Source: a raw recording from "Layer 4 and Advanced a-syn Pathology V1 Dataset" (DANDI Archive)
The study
Alpha-synuclein preformed fibrils, which seed Lewy-like aggregates, were injected into mouse primary visual cortex (V1), and neuronal calcium was imaged there in living mice months later. The collection covers layer 4 (Scnn1a-Cre:GCaMP8s mice, 3-6 months) and an advanced stage of pathology (Thy1-jRGECO1a mice, 11-13 months).

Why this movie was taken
It is one of many runs, a spontaneous-activity run (session 12mpi-spont04) from Thy1-jRGECO1a mouse 1226, 12 months after injection. The file does not say whether this mouse received fibrils or was a control. Two-photon imaging shows jRGECO1a, a red calcium indicator in excitatory neurons that brightens when they fire; it does not label aggregates. Left: fluorescence, fixed contrast. Right: rise above baseline (dF/F against each pixel's 30th percentile in this clip), black 0% to white +29%, same field; fine speckle is noise and embossed edges are tissue motion. The clip is 59.6 s, 150 frames 0.4 s apart, each averaging 4 raw frames (10 Hz), cut from raw frames 1252-1851 of 3000. Frames were rigidly aligned (largest shift 1 px), downsized and smoothed in space and time, so brief or faint events are blunted. Bleaching is uncorrected. Scale, depth and orientation are not recorded. The excerpt was not chosen for its content and may be uneventful.

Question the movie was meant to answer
In a run labelled spontaneous, what calcium activity occurs in excitatory neurons of this V1 field, where, when, and is any of it shared between cells?

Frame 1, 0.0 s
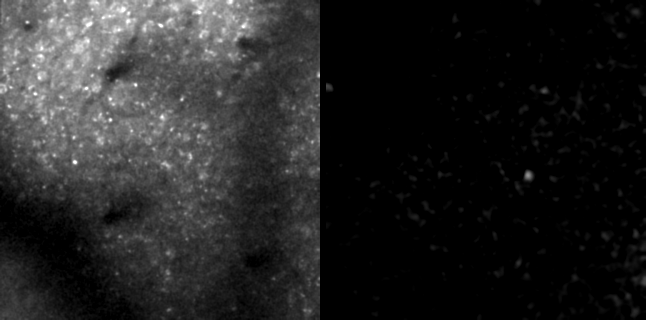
These are excitatory neurons of mouse primary visual cortex expressing jRGECO1a, which brightens when spikes open voltage-gated calcium channels and calcium floods the cell body. Pumps and exchangers then clear that calcium; in V1 of Thy1-jRGECO1a mice the signal halves in only about 0.11-0.18 s (PMC6181368), so a response lasting more than about a second implies continued spiking, although smoothing stretches every event here. Pyramidal cells excite one another and are restrained by unlabelled interneurons. In a spontaneous run, firing would reflect this recurrent circuitry, thalamic input and behavioural state. Alpha-synuclein normally sits in presynaptic terminals, and in somatosensory cortex fibril seeding raised spontaneous activity (PMC8643497), but this mouse's treatment is unknown and aggregates are not labelled.

Faint rounded or ring-like profiles, likely cell bodies with indicator-poor nuclei, lie among many bright puncta. In other work jRGECO1a accumulates in lysosomes as fluorescent, unresponsive puncta (PMC4846379), and ageing neurons gather autofluorescent lipofuscin, so steady puncta need not mean firing. Blood vessels probably cast the dark bands and patches.

The network is mostly quiet now. One compact, roughly soma-sized spot stands clearly above baseline, probably a single active neuron, with a weaker candidate at the field's edge. Nothing indicates a population event. Speckle in the dimmer tissue is probably noise, and the brightest tissue is nearly silent in dF/F.

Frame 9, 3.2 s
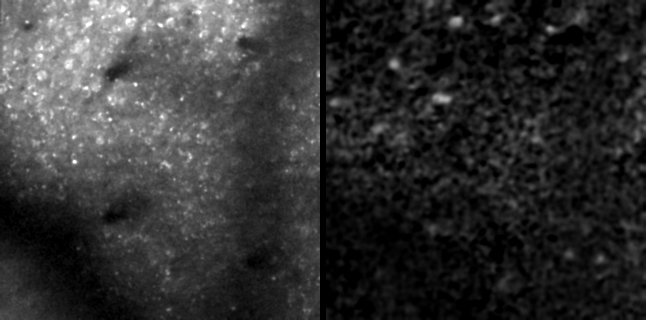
Firing has moved from an isolated cell to a loosely shared rise across the field. The first active neuron is still bright at 0.4 s but has lost its signal by 1.2 s, as expected when calcium is cleared after a short burst. Before it is gone, two or three sources in the bright and upper tissue light at 0.4-0.8 s and fade by 1.6 s. A compact, possibly paired source near the opposite edge from the brightest tissue stands out at 2.0 s and is weaker by 3.2 s, so individual cells are taking turns.

A diffuse signal rises at 0.8-1.2 s, drops back by 1.6-2.0 s, then returns more strongly at 2.8-3.2 s. By then several soma-sized spots are lit in the previously quiet bright tissue. Shared input to many cells could do this, with weak calcium signals in tangled dendrites and axons (neuropil) beneath a few stronger-firing neurons. However, paired bright and dark edges beside a vessel show the tissue shifting slightly as the second rise builds, and movement in depth could also lift the whole field. The compact spots are better candidates for firing than the diffuse rise, and their synchrony remains tentative.

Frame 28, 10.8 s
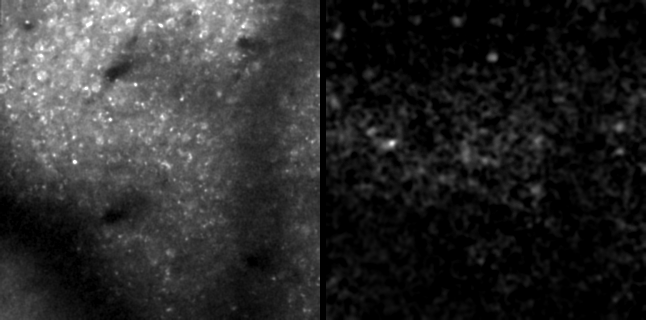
Individual excitatory neurons are still taking turns, some inside field-wide rises and some nearly without one. The elongated source lit at 3.2 s weakens around 4.0-4.4 s, then brightens more at 5.2-5.6 s and has faded by 7.2 s. Either one neuron fired again or, since the peak shifts slightly, a close neighbour did. A second, weaker source brightens with it both times, a hint of shared input, though two coincidences are thin evidence and the diffuse signal is also up then.

One cell in the brightest tissue starts firing at 7.6 s, as the diffuse signal peaks, and stays strong to 8.4 s after that signal has collapsed, so the two share an onset here but not an ending. At 9.2-9.6 s, with little haze, another neuron fires in the dimmer lower tissue, bright enough to stand out in raw fluorescence. Before it fades at 10.4 s an upper neuron and one near the field's edge join, and by 10.8 s a different small source is lit. Such brief, overlapping transients suggest sparse firing, probably short spike bursts. The diffuse rise now forms a band across the field that lasts from about 10.0 to 11.6 s, long enough for regional neuropil activity, though movement in depth could also contribute.

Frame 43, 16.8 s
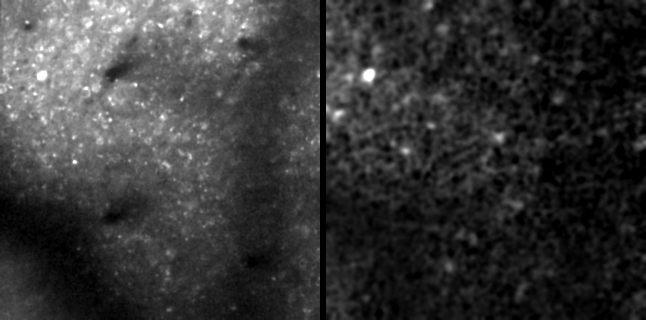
Activity swings from near silence to a loosely grouped burst. After a quiet 12.0 s, the neuron in the dim lower tissue that fired at 9.6 s begins to brighten again at 12.8 s, is strongest at about 14.0 s, is still lit at 14.8 s and has faded by 15.2 s. That outlasts the earlier transients, so it probably fired a spike train or repeated bursts. A mid-field neuron nearly a third of the field away rises with it and is bright at 13.6-14.0 s, but is almost silent by 14.4 s, so any shared drive didn't hold both active. The lower neuron stays lit while the diffuse signal is nearly absent.

A neuron in the brightest tissue then starts rising at 16.0 s and reaches the display ceiling in raw fluorescence by 16.8 s. Its faint, mottled round resting profile becomes a bright disc of the same outline, supporting the idea that such profiles are cell bodies. Several weaker spots and a broad haze rise with it, which could reflect common input and neuropil calcium. However, fine striping in the haze suggests motion contributes, so the synchrony remains tentative.

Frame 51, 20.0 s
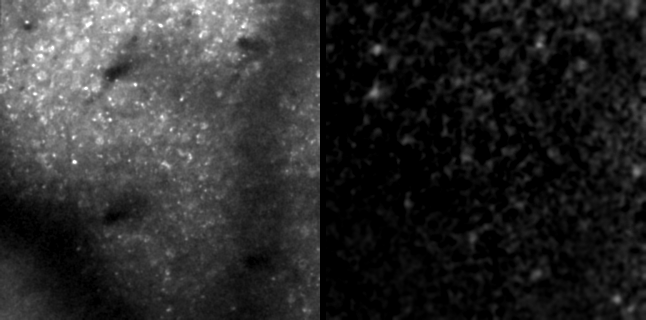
The burst spreads as a staggered relay, with different excitatory neurons peaking one after another rather than together. The strong responder of 16.8 s is weaker at 17.2 s and silent by 18.0 s, fitting calcium clearance after a short burst. Two neurons in the upper tissue appear at 17.2 s; one peaks at 18.0 s while the other fades. By 18.4 s both have given way to others, including a pair in the brightest tissue and a cell far across the field, and some of these stay lit at 18.8 s.

One neuron in the brightest tissue is lit at 17.2-18.0 s, faint at 18.4-18.8 s and bright again at 19.6 s, so it probably fired two bursts. Below it, a tapering source with a thin upward extension appears, possibly a soma with a dendrite.

The haze drops at 18.8 s while several cells remain active, and by 20.0 s little is left of either. A brief rise in shared excitability could favour such clustering without synchronising spikes, but chance overlap isn't excluded.

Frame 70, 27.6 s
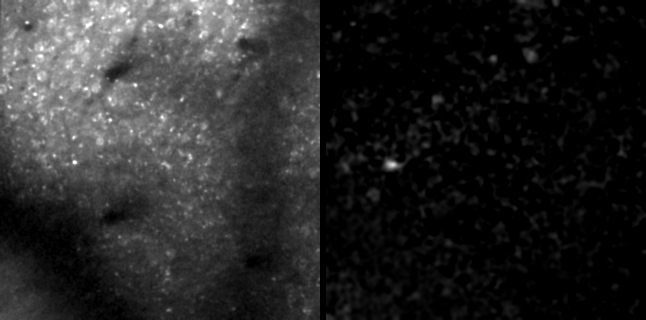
The excitatory network passes through a second loose cluster of firing and settles back to sparse activity. Scattered neurons light as the diffuse signal rises at 21.2 s, and a partly different, larger set is lit at 22.4-23.2 s. The strongest of these, near the far corner of the field, is already bright at 22.0 s before the haze returns, shows in raw fluorescence and is gone by 24.0 s, fitting a brief burst. At 25.2 s the haze partly returns with few cells lit, so it doesn't simply track somatic firing. By 26.4-27.2 s both are nearly absent.

Some neurons probably fire repeatedly: one site is lit at 20.8-21.2 s and again, more strongly, from 22.8 to 24.0 s; another is lit at 22.0-23.2 s and again at 24.8-25.6 s. Their second and first bursts overlap around 23 s but start and end at different times, which fits a slow shared rise in excitability or arousal better than tightly locked input, though chance overlap isn't excluded.

At 27.6 s one compact source in the brightest tissue dominates, probably a neuron firing nearly alone. A steady bright punctum beside it means slight motion could account for its thin tail, so that isn't secure evidence of a dendrite.

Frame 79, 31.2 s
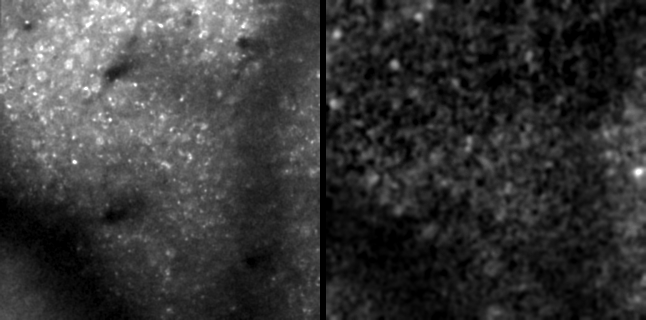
Several excitatory neurons now fire in a staggered, overlapping sequence, again without a common onset. The neuron that dominated at 27.6 s is stronger still at 28.0 s and silent by 28.8 s. By then the recurrent neuron in the dimmer lower tissue has begun to brighten for a third time. It peaks near 30.0 s, clearly in raw fluorescence, is still strong at 30.4 s and has faded by 31.2 s, so it probably fired a sustained train or repeated bursts. A weaker source to one side of it is lit from 29.6 to 30.4 s, perhaps a co-active neighbour.

An upper neuron is lit at 29.6-30.0 s and nearly gone by 30.4 s, just as one in the brightest tissue reaches its strongest response, which holds to 30.8 s. Their overlap across distant parts of the field could reflect raised excitability, but chance remains possible.

The haze starts to surge at 30.8 s, while that bright-tissue neuron is still strong and a new compact source at the field's edge is lighting, and it peaks unevenly at 31.2 s as the earlier cells fade. The haze could be neuropil input or movement in depth; either way, it begins well after the strongest somatic firing did.

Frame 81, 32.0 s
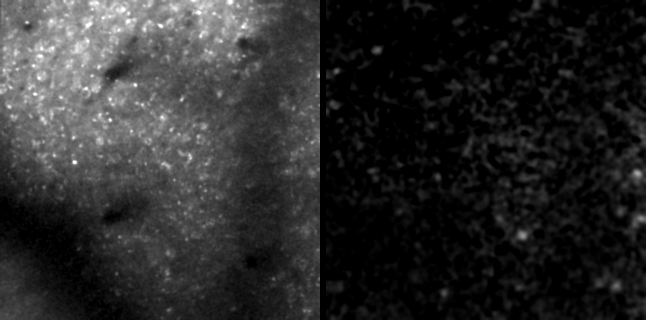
The haze collapses within 0.8 s while a few excitatory neurons stay active or begin firing, again separating cell-body firing from the diffuse signal. The neuron at the field's edge is still bright at 31.6 s and visibly weaker at 32.0 s, fitting calcium clearance after a burst. A smaller source just below it shows from 31.6 s, perhaps a neighbour sharing input, although the two aren't clearly locked in time.

As the edge cell declines, a neuron in the dimmer lower tissue, faint at 31.6 s, brightens by 32.0 s, so the staggered turn-taking continues. In the brightest tissue, one cell lit at 31.2 s is gone by 31.6 s, and a weaker source appears close by; they're probably separate cells, since other spots nearby stay in place.

The haze fades across most of the field and lingers longest away from the brightest tissue. Rapid neuropil calcium decay or a return from movement in depth could both explain that.

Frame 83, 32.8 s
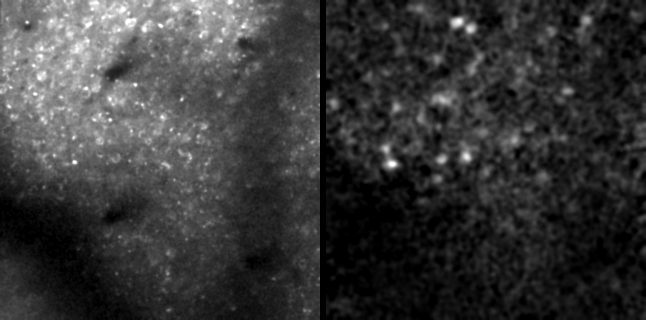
The excitatory network swings from sparse firing into its tightest grouping for some time, with several neurons in the upper tissue brightening within 0.8 s. At 32.4 s one cell near the top edge and a few toward the lower part of the bright tissue are already rising. By 32.8 s most of these are stronger, a close neighbour has joined the top cell, and a new pair near the dark vessel border is among the brightest. One small source peaks at 32.4 s and is already weaker, so onset and decay still differ between cells.

The neuron in the dimmer lower tissue meanwhile fades, as does the edge cell, so activity shifts region rather than rising everywhere. Common input or local recurrent excitation could recruit such a group. The haze also rises, mainly over the upper tissue, which fits neuropil calcium, but uneven movement in depth remains possible. The compact spots are stronger evidence for shared firing than the haze, though a single near-coincidence doesn't establish coupling.

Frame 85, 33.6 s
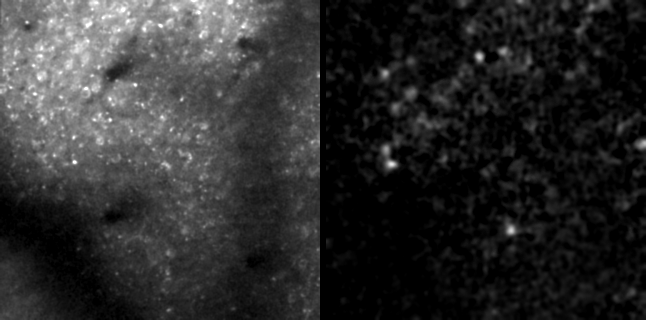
The loose grouping breaks up within 0.8 s, with excitatory neurons leaving it at different times. The top pair and two cells in the lower bright tissue are already weaker at 33.2 s and nearly silent by 33.6 s, consistent with calcium clearance after brief bursts. The pair by the dark vessel border instead strengthens together to 33.2 s, then declines together. This is better evidence of shared activity than a single coincident onset. The brighter of the two is the cell that fired at 28.0 s, when the other stayed dark, so they are more likely two neurons with common input than a soma and dendrite of one cell.

Meanwhile a neuron in the dimmer lower tissue appears at 33.2 s and strengthens by 33.6 s, when another source lights at the field's edge, so turn-taking resumes across the field. A new source in the upper tissue lies beside a dark spot, making local motion a possible contributor.

The haze persists to 33.2 s, then collapses while these compact sources remain. Neuropil decay or a return from movement in depth could explain that, but neither requires the cell bodies to fall silent together.

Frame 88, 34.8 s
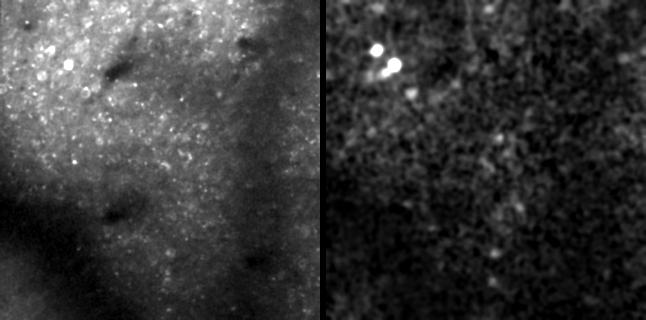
A tight local group of excitatory neurons in the brightest tissue becomes strongly active, giving the clearest case so far of neighbours firing together. One small source is already lit at 33.6 s. The dominant neuron beside it begins weakly at 34.0 s and exceeds the display ceiling by 34.4 s, when a third cell above it appears and then strengthens to the same limit by 34.8 s. The two strongest reach the raw display ceiling as soma-sized discs, so these are probably cell bodies firing bursts or trains, with the ceiling hiding any dimmer nucleus. The small source also strengthens; although it touches the dominant cell, it fired strongly without it at 8.4 s, and the dominant cell fired without it at 30.4 s, so it is more likely a separate neighbour than a process of that cell. A fourth, weaker source nearby stays lit throughout.

The staggered onsets within under a second fit shared input or local recurrent excitation, though chance isn't excluded. Meanwhile the vessel-border pair is nearly silent by 34.0 s, and the edge cell fades.

The haze is almost absent as the group starts and broadens only by 34.8 s, so a field-wide shift in depth is unlikely to explain these cells' onset.

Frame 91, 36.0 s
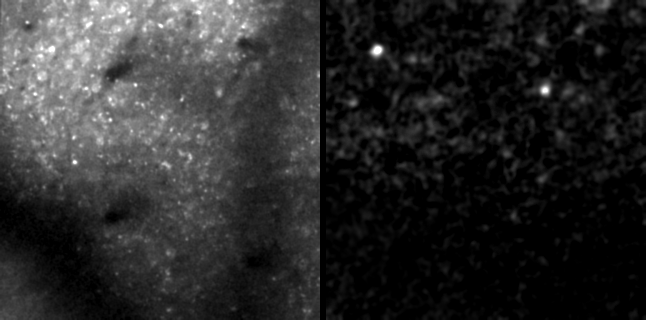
The tight group dissolves one cell at a time, so whatever recruited these neighbouring excitatory neurons did not hold them in step. The dominant neuron and the small source touching it stay strong to 35.2 s, are clearly weaker by 35.6 s and silent by 36.0 s, fitting calcium clearance once spiking stops. Since each has fired without the other earlier in the clip, their joint decline fits two neurons sharing input better than one cell's soma and process. The cell above, last of the three to light, is still bright at 36.0 s, so it probably kept firing after its neighbour stopped.

Elsewhere, a mid-field neuron rises to a peak at 35.2 s and is gone by 36.0 s, when another lights beside the broad dark vessel band, continuing the turn-taking. The haze peaks at 35.2 s and nearly vanishes by 36.0 s, leaving both compact sources lit. Neuropil decay or movement in depth could explain its loss, but these cells' signals clearly don't depend on it.

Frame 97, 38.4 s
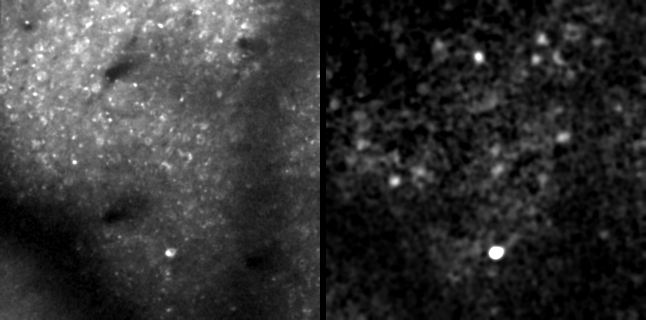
The recurrent excitatory neuron in the dimmer lower tissue fires its largest and most sustained response so far as the network leaves a lull. At 36.4 s little is active except the cell beside the vessel band and the fading last member of the earlier group. The lower neuron starts at 36.8 s, exceeds the display ceiling by 37.2 s and keeps brightening in raw fluorescence to 38.4 s, when it is more than twice as far above baseline as in its earlier bursts. Calcium is probably entering faster than it is cleared, as in a prolonged spike train or closely spaced bursts. A faint, thin streak slanting away from the cell recurs from 36.8 s, possibly a dendrite, though active neuropil or a neighbouring process could look similar.

Firing also becomes crowded elsewhere: at 37.2-37.6 s several cells in the bright and upper tissue are lit together, then change over. One of two near the upper vessel border leads at 37.6 s, its neighbour is clearer at 38.0 s, and both weaken by 38.4 s while another upper cell stays strong. The haze first appears around the lower neuron at 36.8 s, with its onset, and spreads by 37.2 s. This fits raised excitability with local neuropil activity, though the cells' staggered onsets argue against a single trigger and tissue movement could contribute.

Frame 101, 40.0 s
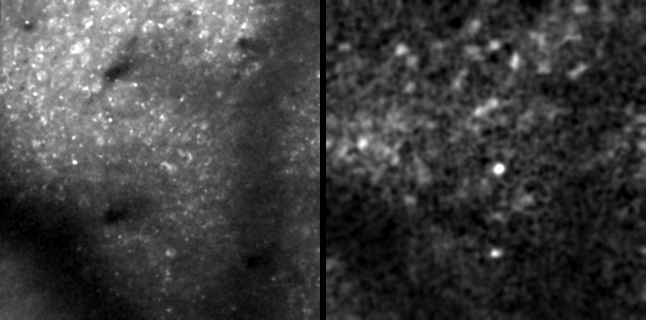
The long-firing neuron in the dimmer lower tissue finally winds down, while other excitatory neurons take over one by one. Its signal falls steadily from 38.8 s, to about half its peak by 39.2 s, yet remains visible at 40.0 s. That is slower than the same neuron's earlier bursts, which dropped by about half within 0.4 s, so tapering spikes probably prolong the decline rather than an inherently slow calcium clearance.

A neuron at the far edge of the field is abruptly bright at 38.8 s, stays strong to 39.6 s and is almost gone at 40.0 s. Being cut by the border, it could have partly shifted out of view as well as stopped firing. The upper cell of 38.4 s fades by 39.6 s, while one in the brightest tissue strengthens gradually to 39.6 s. A mid-field neuron, weakly lit earlier, jumps at 39.6 s and stays strong. These staggered handovers suggest loosely raised excitability rather than a common trigger.

At 40.0 s the haze is the strongest yet, with elongated features and a dark spot beside an upper source. The tissue barely shifts sideways then, so neuropil calcium could account for much of it, but movement in depth isn't excluded and the weak new spots need care.

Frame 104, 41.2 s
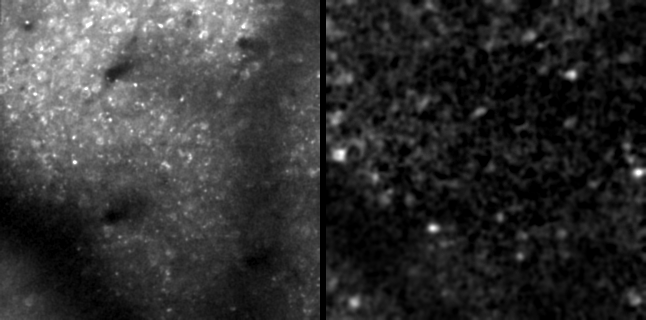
The diffuse signal reaches its highest level of the run so far at 40.4 s, then roughly halves by 41.2 s as excitatory firing moves from mid-field to scattered cells near the edges. The mid-field neuron that jumped on at 39.6 s drops sharply by 40.4 s and is nearly silent by 40.8 s, fitting clearance after a short burst, and the long-firing lower neuron finally fades to near baseline.

A neuron beside the lower vessel patch is faint at 40.4 s and strong from 40.8 s. Cells at opposite edges of the field, one in the upper tissue and one beyond the broad dark vessel band also stand out by 40.8 s, and both edge cells strengthen by 41.2 s. Their near-coincidence across such distances could reflect raised excitability, but chance or a change in depth isn't excluded.

The elongated mid-upper feature of 40.0 s loses one end while the other remains as a compact spot, so it probably held two sources. That spot keeps its strength through 40.8 s while the haze is falling, which makes real firing there likely.

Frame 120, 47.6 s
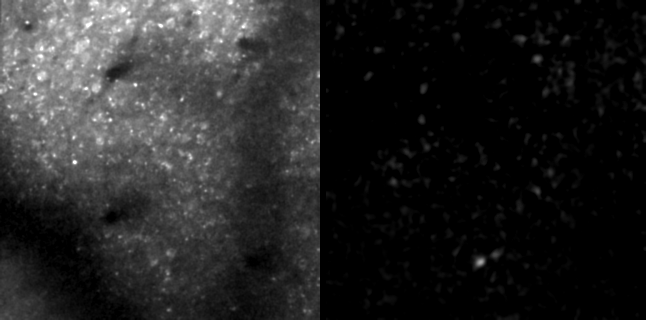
Excitatory neurons keep taking turns, then the network settles close to silence. All the edge cells of 41.2 s have lost their signal by 42.4 s, when two neighbours in the brightest tissue and one in the upper tissue are lit. Only the neighbour at the field's edge stays strong at 43.2 s, so the two were not held in step.

After a weak 44.4 s, scattered neurons light together with a broad haze at 45.2-45.6 s, then mostly give way to others by 46.4 s. Some sites probably fire repeatedly: one in the bright tissue is weak at 44.4 s, dark at 45.6 s and strong at 46.4 s, and the upper neuron of 42.4 s returns by 46.4 s. Raised excitability could favour such loose clusters.

The haze is regional: it stays in the upper tissue from 41.6 to 43.2 s, then is nearly absent. A patch that lasts well over a second and follows no sideways shift of the field fits regional neuropil activity, though a slow tilt in depth could look similar. At 47.6 s it is nearly absent again, yet a lower neuron is clearly active beside a weaker source at the site of the recurrent lower neuron. Both appear cell-like in raw fluorescence, so they could be neighbours sharing input.

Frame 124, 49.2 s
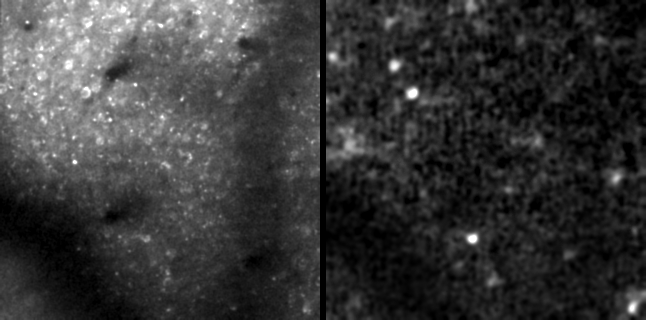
The excitatory network goes from a two-cell handover to widely spread firing within about 0.8 s. At 48.0 s the weaker of the lower neighbours, the recurrent lower neuron, overtakes the first. It is still lit at 48.4 s while its partner is nearly gone, and both are silent by 48.8 s, so any input they share did not lock their firing.

By then a neuron in the brightest tissue, faint at 48.4 s, fires strongly. Its raw fluorescence shows a bright ring around a dim centre, as expected when calcium-bound indicator fills cytoplasm around an indicator-poor nucleus. A neighbour strengthens alongside it, as does another lower neuron near the pair. Sources in the far corner and near the opposite edge, already hinted at 48.4 s, also rise; all stay lit at 49.2 s, as another edge cell joins.

These near-coincident onsets across distant tissue are a good case for shared excitability, perhaps arousal-related. The haze jumps at 48.8 s along with them. Because neighbouring frames are blended, the faint hints at 48.4 s don't show that the cells led. Neuropil input fits the joint rise, and movement could add to it, but a diffuse change alone doesn't explain such compact, selective cells.

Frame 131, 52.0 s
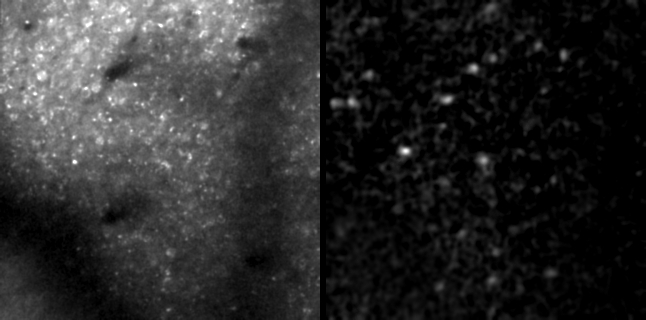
The first members of the widespread burst drop out within a second, but other excitatory neurons replace them, so activity stays spread out for about two seconds before thinning. The two strong neighbours in the brightest tissue drop together by 49.6 s, and the raw ring of the stronger one dims, fitting calcium clearance after brief bursts. The far-corner cell fades over the same time, while the lower neuron stays strong to 49.6 s before weakening. A source just below it, weak until then, jumps at 50.4 s, peaks at 50.8-51.2 s and is nearly gone by 52.0 s, another unsynchronised handover.

One neuron low in the bright tissue is strong at 50.0 s, faint at 51.2 s and strong again by 52.0 s, so it probably fired two bursts. Several other bright and upper-tissue cells light at staggered times; a side-by-side pair near the edge appears at 51.6 s, but motion striping there just before makes it less secure.

The haze stays high to 50.8 s, strongest beside and within the brightest tissue, then has nearly vanished by 52.0 s with these last sources still lit. Any raised excitability therefore outlives the widespread neuropil signal in only a few cells.

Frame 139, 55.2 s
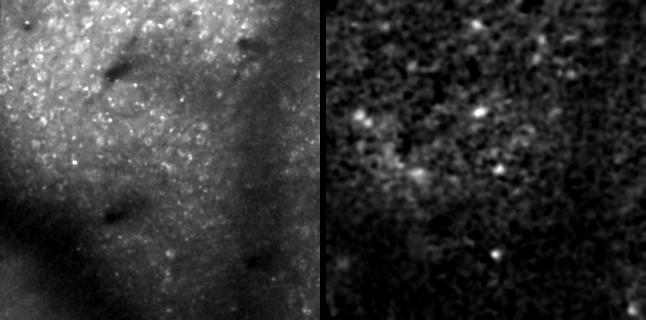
The excitatory network thins to a few strongly firing neurons, then recruits a new, widely spread set. Most sources of 52.0 s fade by 52.4 s, while one upper cell brightens and stays strong to 53.2 s. By then a neuron near the top of the brightest tissue exceeds the display ceiling, with almost no haze. It remains strong to 54.4 s and then fades, still faintly lit at 54.8 s, fitting a spike train followed by calcium clearance. A small source touching it starts and peaks later, at about 54.0 s, so it is perhaps a neighbour rather than part of the same cell.

At 54.8 s the recurrent neuron in the dimmer lower tissue, a corner cell already faint at 54.0 s, and a pair near the upper vessel border are lit. The pair then weakens as a mid-field neuron and two neighbours in the bright tissue strengthen by 55.2 s, so even this grouping is staggered.

The haze returns alongside, including a blurred patch at the bright tissue's lower margin that could be local neuropil or out-of-focus cells. Raised excitability fits, but the tissue also makes its largest sideways shift of the run so far between 54.0 and 55.2 s, so an accompanying change in depth may contribute to the diffuse part and to the weaker spots.

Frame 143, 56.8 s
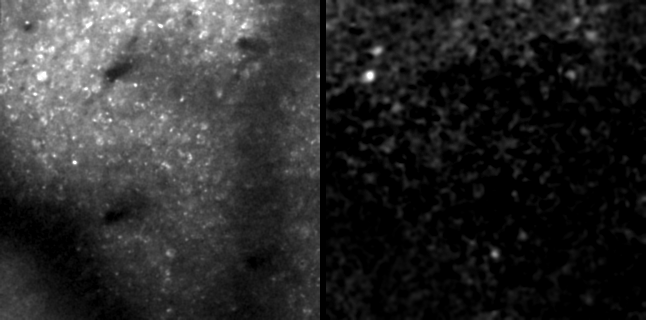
The spread-out set of firing neurons dissolves, and one excitatory neuron in the brightest tissue takes over almost alone. The mid-field neuron stays strong to 55.6 s, then fades over about 0.8 s, as expected for calcium clearance after a burst. The two neighbours in the bright tissue part company: one drops by 55.6 s while the other remains strong, so shared input, if any, didn't hold them in step. A source near the field's edge briefly brightens around 56.0 s as the corner cell declines, and the lower neuron of 54.8 s dims slowly but is still visible, perhaps sustained by occasional spikes.

The new dominant neuron, the same one that fired strongly at 16.8 s, appears clearly at 56.4 s and strengthens by 56.8 s, again as a soma-sized disc in raw fluorescence. A weaker neighbour was already lit at 56.0 s, so common drive is possible but their onsets differ.

The haze recedes to the upper tissue as this cell intensifies. Its firing doesn't need a field-wide rise, although the cell lies in the region where haze remains, so a local shared input isn't excluded. The blurred patch fades with the haze, which fits neuropil but doesn't exclude movement in depth.

